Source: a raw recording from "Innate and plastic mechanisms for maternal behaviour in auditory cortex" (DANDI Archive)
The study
The authors imaged calcium in excitatory or inhibitory neurons of the auditory cortex of female mice during pure tones, recorded pup distress calls and altered calls, before and during co-housing with a mother and litter, to ask how responses to pup calls depend on innate factors, experience and oxytocin.

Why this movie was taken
It is one of many recordings made to compare responses across sounds and stages of co-housing; it was not chosen for its content. Mouse NV33 (C57BL/6 in the metadata), a pup-naive virgin female at baseline, was imaged in vivo by two-photon microscopy. One grey panel shows a calcium indicator (type not recorded) in inhibitory neurons; a cell brightens as calcium rises with firing. Pitch-shifted versions of a pup call were played; the session label suggests call j1a, listed as non-prototypical, shifted by 3, 6 and 12 semitones. Sound times are not stored. The clip is raw frames 720-953 of 980, about 0.26 s apart, 0 to 58.62 s. A 5-frame running mean (1.3 s) and slight smoothing blur brief events; fine flicker is photon noise. Contrast is fixed; motion and bleaching are uncorrected; orientation may be rotated or mirrored; scale is not recorded.

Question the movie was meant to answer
Does calcium in individual inhibitory neurons change while pitch-shifted pup calls are played to a naive female, and if so, in which cells and when?

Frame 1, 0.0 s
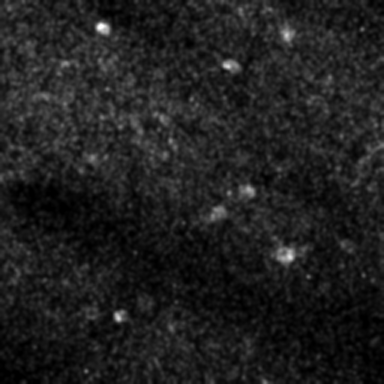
Inhibitory neurons in auditory cortex, a sparse minority, release GABA onto nearby excitatory cells and onto each other, shaping how strongly and how long cortex answers a sound. Thalamic and local excitatory inputs drive them; when they spike, voltage-gated channels admit calcium, which the indicator binds and pumps and buffers then clear. Calcium therefore follows firing with a lag, and single spikes may go unseen. The experiment asks whether pitch-shifted pup calls engage these cells in a female without pup experience, whose tuning is not yet changed by co-housing.

At this moment about seven or eight somata stand out from the dim tissue, fitting the sparse labelling. One large cell has a bright rim around a dimmer centre and short processes leaving it, as expected of an indicator kept out of the nucleus. Two or three compact cells are uniformly bright; they may be active, strongly expressing or filled with indicator, and one frame cannot separate these. Two neighbouring cells are fainter, with lower calcium or less indicator. The mottled background, enlarged in the close-up, is probably neuropil, dendrites and axons with a few dim somata, and the darker band probably lies under a surface vessel. This frame is a reference rather than a resting baseline: in other recordings with pitch-shifted calls, from this mouse and another, the whole field brightens in a 10.2 s cycle, and the clip starts at the rising point of that cycle.

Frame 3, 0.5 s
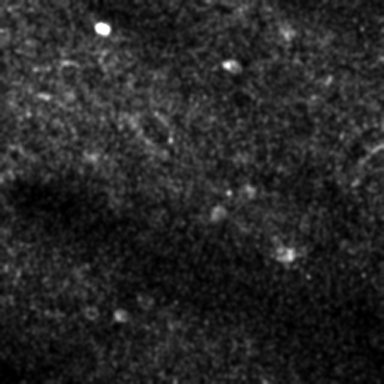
A wave of calcium probably starts in the inhibitory network here. The diffuse neuropil signal, from dendrites and axons, rises by roughly a third below the upper-edge cell and more weakly across the rest of the field. The compact upper-edge cell brightens with it until its soma is saturated, which would fit spiking that admits calcium faster than pumps and buffers remove it. In other recordings with pitch-shifted calls the field brightens every 10.2 s at fixed points of the frame count, and this rise falls on one of them. A sound is therefore a probable trigger, although sound times are not stored and the 1.3 s averaging hides the true onset.

The brain probably moves slightly in depth as well. The diffuse cell in the opposite upper region, one of the paired cells, the small lower cell and a faint cell beyond the large one all dim, so their dimming is weak evidence of reduced firing. Thin processes, a small spot beside the pair and a faint ring-shaped soma become clearer, through calcium, focus or both. Tones can trigger small whisker and body twitches in mice (PMC13326863), so a response and a movement could begin together.

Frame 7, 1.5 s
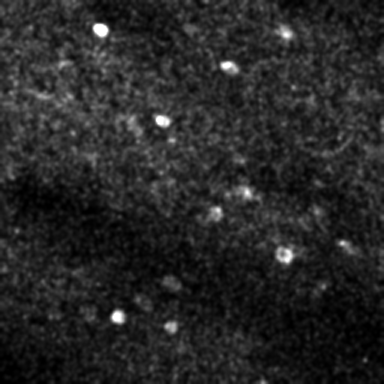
Many inhibitory somata now gain calcium together, probably as a shared burst just after the neuropil peaks, though a depth shift adds to it. The neuropil signal is highest near 1.0 s and already falling at 1.5 s. From about 0.8 s a compact soma between the upper-edge cell and the pair goes from invisible to nearly saturated, the small lower cell more than doubles, and a neighbour of it, both members of the pair, the diffuse upper cell and the soma beyond the large cell all brighten. Excitatory drive arriving with a sound would recruit many interneurons at once, and thin neurites generally fill and clear faster than somata, which fits this order.

Movement is also real. The tissue slides sideways fastest near 1.0 s, the large cell regains a clean ring around its nucleus, and a curved process, or perhaps a vessel wall, is replaced by an arc well to one side. Part of the recovery of the cells that had dimmed may therefore be refocusing.

The upper-edge cell stays saturated, hiding any decay, so the course of its earlier rise remains unresolved.

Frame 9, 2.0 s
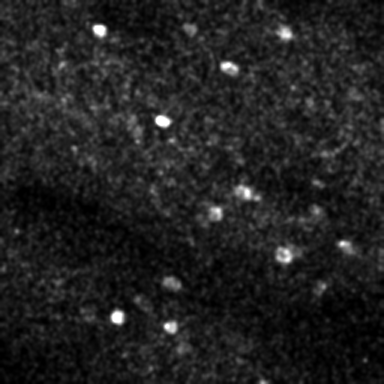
The shared calcium rise approaches its height in many inhibitory somata while the neuropil signal falls away, so the neurites are probably already clearing calcium as the cell bodies still fill. Faint somata strengthen steadily: one near the upper edge between the compact and diffuse cells, two near the small lower cell, and one beyond the large cell. The small lower cell and both members of the pair also brighten, and the compact soma between the upper-edge cell and the pair fills to saturation.

A continuing depth shift could bring in the same somata, and the thin streak and the arc breaking up beside the large ring cell show that focus still matters. The sideways slide of the tissue has nearly ended, however, while these cells go on brightening, which makes movement alone a poorer account.

The neuropil dims most on the side of the upper-edge cell, where synaptic drive was strongest or the labelled processes are densest. The saturated area of the upper-edge cell shrinks clearly, so its calcium is probably starting to clear before that of the later cells.

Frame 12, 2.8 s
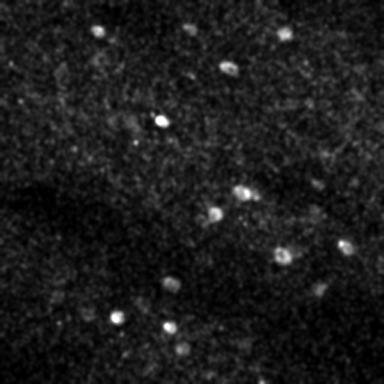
The upper-edge cell now fades clearly: its soma loses nearly half of its signal in about 0.8 s, continuing the shrinkage seen earlier. If its rise was a burst, this is probably pumps and buffers clearing calcium after firing slowed, and the smooth decline fits an indicator that releases calcium slowly. The soma below and beside the diffuse upper cell and the small lower cell also begin to decline, and the neuropil is back near a low level, as would follow a brief shared drive.

Cells do not all turn over together. The soma to the side of the large ring cell fills out from a small bright patch into a rounded body and the upper member of the pair keeps gaining, while the compact soma between the upper-edge cell and the pair stays saturated, although its saturated area has begun to shrink.

Depth drift still contributes, since a very faint hollow soma emerges in the neuropil below the upper-edge cell while the arc and a faint body above the large cell fade. Cell bodies, being about 10 micrometres wide, change brightness relatively little when displaced a few micrometres (PMC7318612), so these large declines favour calcium.

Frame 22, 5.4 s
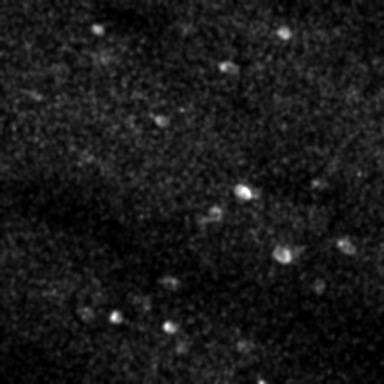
Most of the inhibitory somata that rose together now decay together, the pattern expected when firing has stopped and pumps slowly clear calcium. The compact soma between the upper-edge cell and the pair fades smoothly from about 2.6 s, losing half of its signal in roughly two seconds while its outline stays in place. The dimmer of the pair falls to a hollow ring, the lower somata weaken at their own slower rates, the soma beyond the large cell loses signal, and the faint soma near the upper edge disappears. This common decay after a common rise makes a shared burst at about 1 to 2 s the best explanation, and the timing of that rise on the cycle seen in other recordings makes a sound its probable trigger.

The upper member of the pair is the exception, gaining a little signal and holding it, so the whole field has not simply left focus. The large cell dims slightly although its dark nuclear centre fills in, a sign that the plane still shifts somewhat through its cytoplasm. Early saturation hides the peak of the brightest cells, and drift may add to individual losses.

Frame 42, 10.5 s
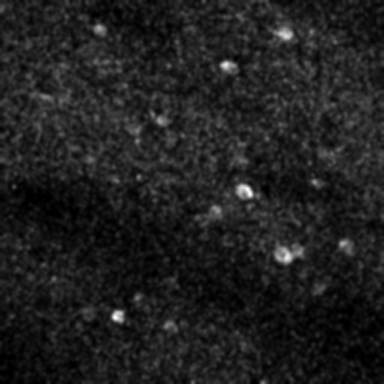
A second, smaller wave of calcium probably begins about 10 s after the first, with the lower inhibitory neuron farther from the large cell responding most. That cell and its neighbour first finish their decline, the farther one reaching a low level by about 6.9 s and the nearer by 7.7 s. The farther one flickers weakly near 9 s, then climbs steeply from about 10.0 s and is bright at 10.5 s, while the nearer gains only a little. Renewed spiking would refill one cell and spare the other if they receive different inputs.

The neuropil strengthens over the same half second, and the large cell, the upper member of the pair, the compact soma above the pair and a small body beside the large cell all gain. Few structures fade, which fits added calcium better than a change of plane. The rise falls on the 10.2 s cycle seen in other recordings, so another sound is a probable trigger.

Some drift continues between the waves. The upper member of the pair turns from a solid soma into a rim around a dim centre and the large cell's nucleus reopens, probably because the plane cuts nearer their middles.

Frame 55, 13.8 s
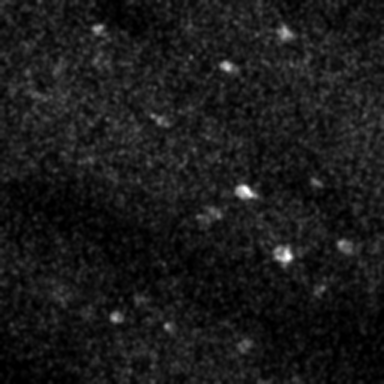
The lower inhibitory neuron farther from the large cell completes a clear rise and fall, a probable burst followed by calcium clearance. Its soma climbs to saturation by 11.0 s, peaks near 11.5 s, then fades steadily to a modest round body by 13.8 s, while its neighbour stays faint. A slow fall in a soma that keeps its place fits pumps and buffers working after spiking slows.

The neuropil peaks first, near 11.0 s, and has returned to a low level by about 12.3 s. The large cell gains about half again over its level before the wave and keeps most of that, and the compact soma above the pair climbs to a weaker peak near 12.0 s and then thins to an outline. A common pulse of excitatory input would give this sequence of quick neurites and slower somata. It comes about 10 s after the first wave and on the cycle seen in other recordings, so a sound probably triggered it, though which pitch was played is unknown.

Some focus change persists: the body beside the large cell vanishes, a faint soma emerges in the lower tissue, and the upper member of the pair fills its dim centre and shows a process.

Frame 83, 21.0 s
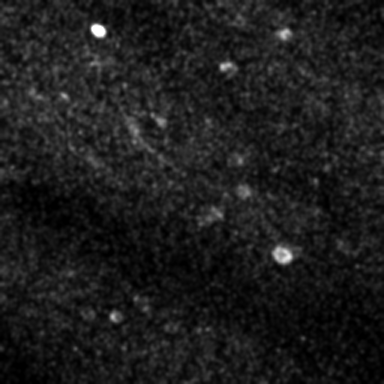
The upper-edge inhibitory neuron brightens again, in two stages that probably have different causes. It gains slowly from about 18.4 s while the upper member of the pair fades unevenly, falling fastest from 18.9 s. That exchange between two distant cells looks like the plane drifting toward the depth of 0.5 s. From about 20.2 s its signal climbs much faster, saturating by 21.0 s, and this stage coincides with a widespread rise of the neuropil and a gain in the large cell.

The second stage comes about 10 s after the previous wave and on the cycle seen in other recordings, so a third sound-driven input is probable, weaker in most somata than before. The lower neuron that answered the previous wave gains only slightly this time. Different pitch-shifted calls, or adaptation, could recruit different interneurons, but the shifting plane also changes which cells can be seen.

Thin processes sharpen in the upper neuropil and a small body appears beside the pair, through focus, activity or both. The body beside the large cell fades to a trace, while the large cell shows a clean cytoplasmic ring around its nucleus.

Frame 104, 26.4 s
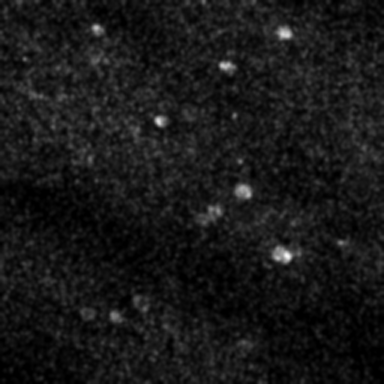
The large inhibitory neuron probably carries the strongest calcium rise of this interval, peaking near 23 s and losing most of its gain by 26.4 s. It brightens over the three seconds after the field-wide rise near 21 s, reaching its highest level so far, then fades smoothly while staying in place. Its nuclear centre fills in near the peak, so a cut through cytoplasm may add to the gain, but the slow rise and fall fit accumulating spikes followed by clearance.

The upper-edge neuron fades mainly between 22.0 and 24.6 s as the neuropil settles. The upper member of the pair recovers by 22.8 s, the soma beyond the large cell returns by 22.0 s and the thin processes vanish, so the plane is probably also moving back, and depth and clearance cannot be separated in the upper-edge cell.

The compact soma above the pair gains modestly by 22.3 s, dips, then rises further to a solid body near 25.6 s with a short process briefly visible. This second rise follows no field-wide change and could be spontaneous firing or refocusing; it stays well below its earlier saturation. The other lower neurons show only faint rings and no clear burst.

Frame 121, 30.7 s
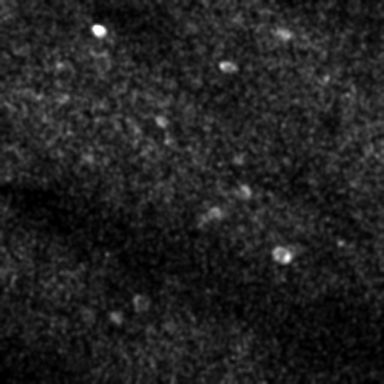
The upper-edge inhibitory neuron brightens for a third time, through a burst, a return to focus or both. Its soma is modest until about 27.4 s, rises steadily over the next 1.5 s and is partly saturated from 29.2 to 30.7 s, while the large cell changes little and the thin processes that accompanied earlier rises do not clearly return with it. Repeated spiking could keep calcium entering faster than pumps remove it, but saturation hides the peak.

Refocusing still contributes. The upper member of the pair fades as the upper-edge cell rises, the same exchange as before 20 s, and the diffuse upper cell weakens too. The compact soma above the pair dims by 27.1 s and thins to a broken ring by 29.2 s as a hollow neighbour emerges beside it; the first partly recovers as the second fades by 30.7 s.

A new neuropil rise begins at about 30.5 s across the whole field, again about 10 s after the last and on the cycle seen in other recordings, so a sound is its probable trigger. The upper-edge rise started nearly three seconds earlier and therefore was not a reply to it.

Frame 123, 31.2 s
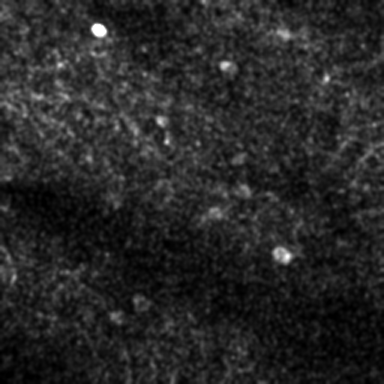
Calcium floods the neuropil across the whole field, probably because a sound has driven dendrites and axons of many inhibitory neurons at once. In half a second the upper neuropil brightens by about a third and resolves into thin strands, and the rest of the tissue brightens with it. This is the fourth such rise at intervals of about 10 s, on the cycle also seen in other recordings with these sounds, so chance drift is a poor explanation. Curved processes, or possibly vessel walls, sharpen at both sides of the field.

Some somata join in: the large cell gains signal and the upper-edge neuron's saturated area grows by more than half, while a small spot just below the compact soma above the pair sharpens, perhaps a process or another cell. Others do not. The upper member of the pair weakens, the small body beyond the large cell nearly disappears, and the soma between the upper-edge and diffuse cells becomes uneven. Those losses probably reflect a shift in depth, either drift that was already under way or a twitch triggered by the sound. Strands may therefore be sharper partly through focus.

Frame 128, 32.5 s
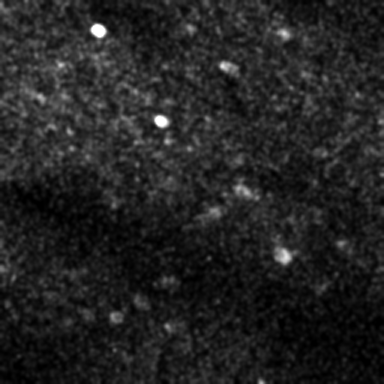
The compact soma above the pair bursts again, with calcium probably entering faster than pumps remove it. It starts to gain signal by 31.7 s, just as the neuropil reaches its peak, and becomes a solid, saturated body by 32.5 s, following the field-wide rise by about a second as it did near 1 to 2 s. A sound that first drives neurites and then fires this cell would explain the order, although the 1.3 s averaging blurs it. The spot just below it dims at the end, so the two do not stay together.

Refocusing probably helps. The thin processes and neuropil strands fade, mostly after 32.0 s, as the upper member of the pair, the body beyond the large cell, a faint soma near the upper edge and two in the lower tissue emerge. This resembles 1.5 to 2.0 s, when the compact soma also saturated. The similar passage around 22 s left it much dimmer, however, which suggests that depth alone does not set its brightness. The upper-edge neuron stays saturated, hiding any change in its calcium.

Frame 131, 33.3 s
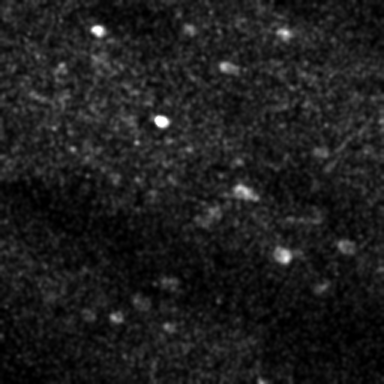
The field-wide calcium rise is being cleared, while individual inhibitory neurons run on different clocks. The upper neuropil loses most of its gain within about 1.5 s of its peak, as thin neurites would when input stops. The upper-edge neuron follows, its saturated area shrinking step by step after 32.5 s; pumps and buffers clearing calcium after spiking slows would do this, as would a soma leaving focus.

The compact soma above the pair does not follow either of them. It reaches its highest level near 33.0 s and stays saturated, so it probably fires for longer or clears calcium more slowly; saturation hides its exact course.

A depth change accompanies this. The soma beyond the large cell grows from a small patch into a rounded body with a dimmer centre, the upper member of the pair strengthens as the lower breaks into a diffuse outline, and a straight process and a short horizontal one sharpen on the large cell's side of the tissue. The plane is therefore probably returning toward the layer crossed at 2.0 to 2.8 s.

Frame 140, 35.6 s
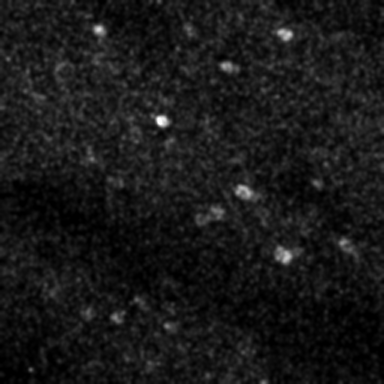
The compact soma above the pair starts to lose signal in place, as expected if spiking has slowed and pumps are beginning to clear its calcium. It stays saturated until about 34.8 s, then its saturated area shrinks by 35.3 s and more clearly by 35.6 s. The elevation has lasted about three seconds after the neuropil subsided, so this cell probably kept firing beyond the brief input that the neuropil reported, or clears calcium slowly. The fade is only beginning and saturation hides any earlier decline.

Depth drift remains a partial rival, because a faint hollow soma reappears below the upper-edge neuron, the lower of the pair resolves into two adjacent bodies, the upper shows a dimmer centre, the straight process vanishes and a small body emerges near where it ended.

The upper-edge neuron keeps fading, fastest before 34.3 s, while the diffuse upper cell becomes brighter and more compact. With the neuropil also dimming, inhibitory cells show no new shared rise in this interval, and each returns toward rest at its own rate.

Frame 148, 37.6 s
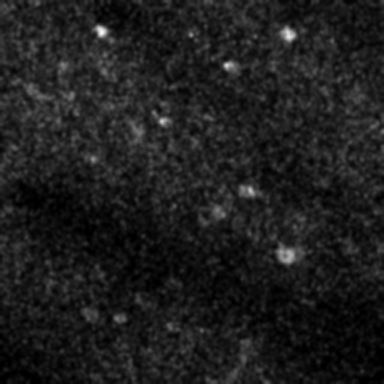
The compact soma above the pair probably clears calcium after spiking slows, and its fade in place repeats the one after 2.6 s. It loses signal fastest between 35.6 and 36.3 s, then more slowly to a small, modest body by 37.6 s. During the fast phase the large cell and the upper member of the pair hold nearly steady, so a common loss of focus explains that part less easily. A short process or neighbouring spot sharpens against the soma from about 36.3 s, however, so depth probably adds to the later decline.

Movement then dominates. The tissue slides steadily sideways after 36.5 s, the upper member of the pair weakens, the soma beyond the large cell fades to a trace and the large cell's nuclear ring becomes clean, much as at 21.0 s. The upper-edge neuron dips until about 36.6 s and then brightens again as the upper neuropil strengthens and a process appears in the lower tissue. This gradual neuropil gain comes about three seconds before the next expected point of the 10 s cycle, so a change of plane, or activity tied to the animal's own movement, explains it better than a sound.

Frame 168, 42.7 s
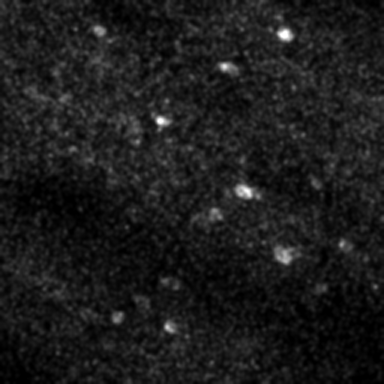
The compact soma above the pair is again a good candidate for a burst, with renewed spiking probably admitting calcium faster than pumps remove it. It falls to a faint body by 39.4 s, recovers modestly by 40.2 s and then jumps to saturation by 41.0 s, while the large cell and the lower member of the pair change little. The jump falls on the 10.2 s cycle of the earlier field-wide rises, so a sound is a probable trigger, but the neuropil gains only slightly this time and the shared input seems weak. The diffuse upper cell also steps up to saturation by about 41.5 s. By 42.7 s the compact soma's bright area has shrunk, an early sign of clearance.

Before that, near 39 to 40 s, both lower neurons and the lower member of the pair brighten and the large cell gains briefly, while the tissue is displaced sideways farther than at any other time. This precedes the cycle, so it is movement through focus or activity accompanying movement, and the two cannot be separated.

The upper-edge neuron fades by 40.2 s and stays dim. By 42.7 s the upper member of the pair is bright again, the large cell's nuclear centre fills in and the nearer lower neuron brightens a second time, through refocusing or added calcium.

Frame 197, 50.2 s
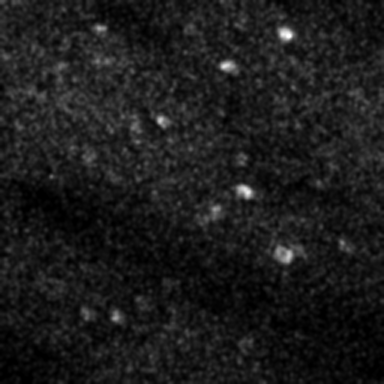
The compact soma above the pair probably clears calcium after its firing slowed, which strengthens the case that its jump at 41.0 s was a burst. It loses most of its signal between 42.7 and 44.0 s, reaches its faintest near 45.3 s and then shows a hollow ring at 46.6 to 48.9 s. That ring suggests the soma is still in the plane, with dim cytoplasm around its nucleus. Both members of the pair and the large cell change little during the fast fall, and a thin streak in the neuropil persists, so a general loss of focus explains it less well.

One lower soma fades over the same step and is gone by 45.3 s, through its own calcium clearance or local refocusing. By 50.2 s drift probably resumes: the large cell's dark nucleus reopens, the soma beyond it weakens and a small body emerges above the pair. The compact soma's partial refilling by then is therefore ambiguous, and no call can be assigned.

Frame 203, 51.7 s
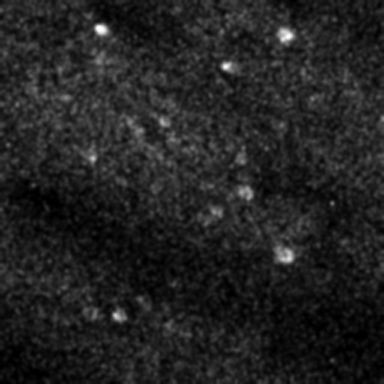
A sixth field-wide calcium rise begins, probably driven by another sound, while the upper-edge inhibitory neuron also comes back to high signal. The upper neuropil starts to brighten near 50.9 s and strengthens quickly into thin strands after 51.2 s, about 10 s after the compact soma's last jump and on the cycle of the earlier rises. The large cell and one lower soma gain modestly with it, while the diffuse upper cell stays bright.

The upper-edge soma is lowest near 50.2 s, begins to gain slightly before the neuropil and first saturates by about 51.5 s. Part of that is probably refocusing, because the upper member of the pair opens from a solid body into a dim ring over the same second, the same exchange as near 20 and 28 s, and the soma beyond the large cell and the body against it fade to traces. Renewed spiking may add calcium once the shared input arrives.

The compact soma above the pair loses its partial refilling by 50.9 s and then holds as a small body with a short process. That refilling came before this wave, so it was spontaneous activity or refocusing, and the cell does not clearly answer the wave so far.

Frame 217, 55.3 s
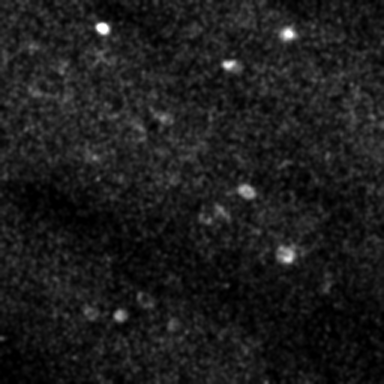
Several inhibitory neurons hold extra calcium during and after the sixth field-wide rise, each with its own time course. The neuropil peaks near 52.5 s, stays raised until about 54.3 s and has subsided by 55.3 s. The large cell peaks near 52.7 s, the lower soma gains by 52.5 s, and the elongated neighbour of the compact soma is bright from 52.7 to about 54 s. The diffuse upper cell jumps to saturation near 54.0 s and then starts to fade. Shared input followed by cell-specific firing and clearance would produce such a sequence.

The upper-edge neuron's saturated area grows until about 54.5 s and then shrinks while its soma stays very bright. Its signal climbs as the upper member of the pair recovers, so the exchange through depth seen earlier explains it less well here, and continued spiking or slow clearance is probable.

Movement still matters. The tissue slides sideways after 53.8 s, the upper member of the pair becomes a solid oval, the body above it fades, the lower member separates into two dim outlines, and a faint lower ring emerges. The compact soma above the pair stays modest, whereas it saturated near 32.5 s, which favours added calcium then.

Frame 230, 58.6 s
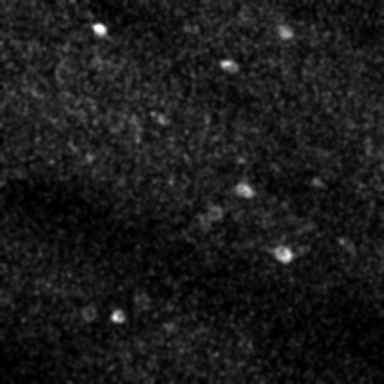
The compact lower inhibitory neuron probably fires on its own while the diffuse upper cell clears calcium, though movement still blurs both readings. The lower soma doubles from about 55.6 s to near-saturation by 56.6 s, holds to about 57.6 s and dims by 58.6 s, while two faint neighbours weaken. It rises about five seconds after the last field-wide wave and with little neuropil change, so spontaneous firing or a late discharge is likelier than a direct reply to a sound. The diffuse cell keeps fading to a modest body, as clearance after firing slows would produce. A curved process beyond the pair vanishes, bodies emerge beside and above the large cell, and that cell brightens before its nucleus clears by 58.1 s.

The upper-edge neuron stays partly saturated until the end, but its saturated area more than halves in the last second and a half, so its prolonged elevation is probably starting to clear.

The clip ends between waves, with individual cells changing separately. The regular neuropil rises, about 10 s apart and in phase with other recordings of these sounds, are the strongest evidence that sound engages this network; which pitch was played at each remains unknown.

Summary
Inhibitory neurons in auditory cortex integrate thalamic and local excitatory input, and their GABA release limits how strongly and how long cortex responds. Their spikes admit calcium, which buffers and pumps then clear. Over this minute the neuropil brightened across the field near 1.0, 11.0, 21.2, 31.7 and 52.5 s, and weakly near 41.7 s, a rhythm of about 10.2 s. Somata joined in varying combinations. After the first rise eight or more brightened together by 2.0 to 2.8 s and most decayed together by about 8 s. A lower neuron rose from 10.0 s, saturated near 11.0 s and faded by 13.8 s. The large cell peaked near 23 s. The compact soma above the pair saturated near 2, 33 and 41 s and faded in place each time. The upper-edge neuron was bright near 1, 21, 29 to 33 and 52 to 58.6 s. The brain also moved sideways and in depth, making some cells trade places in focus. Those losses and gains, especially the exchange between the upper-edge cell and the upper member of the pair, cannot be assigned to firing.

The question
Calcium does change in individual inhibitory neurons, and part of the change is probably sound-driven. Sound times are not stored, but the neuropil rises fall on the same points of the frame count, every 40 frames, as in three other recordings with pitch-shifted calls from this mouse and another, which chance drift would not produce. The best candidate responder is the compact soma above the pair, strong after the rises at 1, 31 and 41 s, weak at 11 and 21 s, and absent at 52 s. Next are the lower neuron farther from the large cell (1 to 5 s and 10.0 to 13.8 s) and the large cell (11, 21 to 26 and 52 s). The upper-edge neuron gains after several rises, but starts too early before those at 20 and 30 s, and depth contributes. The lower neuron's rise at 56 s and the compact soma's at 25 s are off the rhythm and may be spontaneous. Six cycles, saturation, a 1.3 s average and movement limit all of this. Sound-triggered twitches (PMC13326863) could add movement or arousal to the response, and which pitch drove which cell is unknown. Motion-corrected, unsaturated traces aligned to the real sound times would be needed.

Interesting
1. Successive cycles differ greatly: the neuropil rise near 31.7 s is about three times that near 21.2 s and far larger than that near 41.7 s. Different pitch shifts, adaptation or arousal could set the size, and a changing plane could alter what is sampled. Confidence that size varies is high; the cause is unknown. Aligning to the stimulus list while recording pupil and running would test this.

2. Nearby inhibitory cells answer different cycles, such as the two lower neurons, which rise together near 2 s but separately near 11 s. They could be different subtypes, such as parvalbumin or somatostatin cells, or receive different inputs. Confidence is moderate, because they may lie at different depths. Volumetric imaging followed by subtype staining would separate these possibilities.

3. The upper-edge neuron tends to brighten when the upper member of the pair dims, yet it stays bright for about 7 s at the end as the other recovers. Movement in depth probably explains the exchange, and sustained firing or slow clearance the final elevation. Confidence is low. An inert structural label and lower-gain imaging with targeted electrical recording would test it.

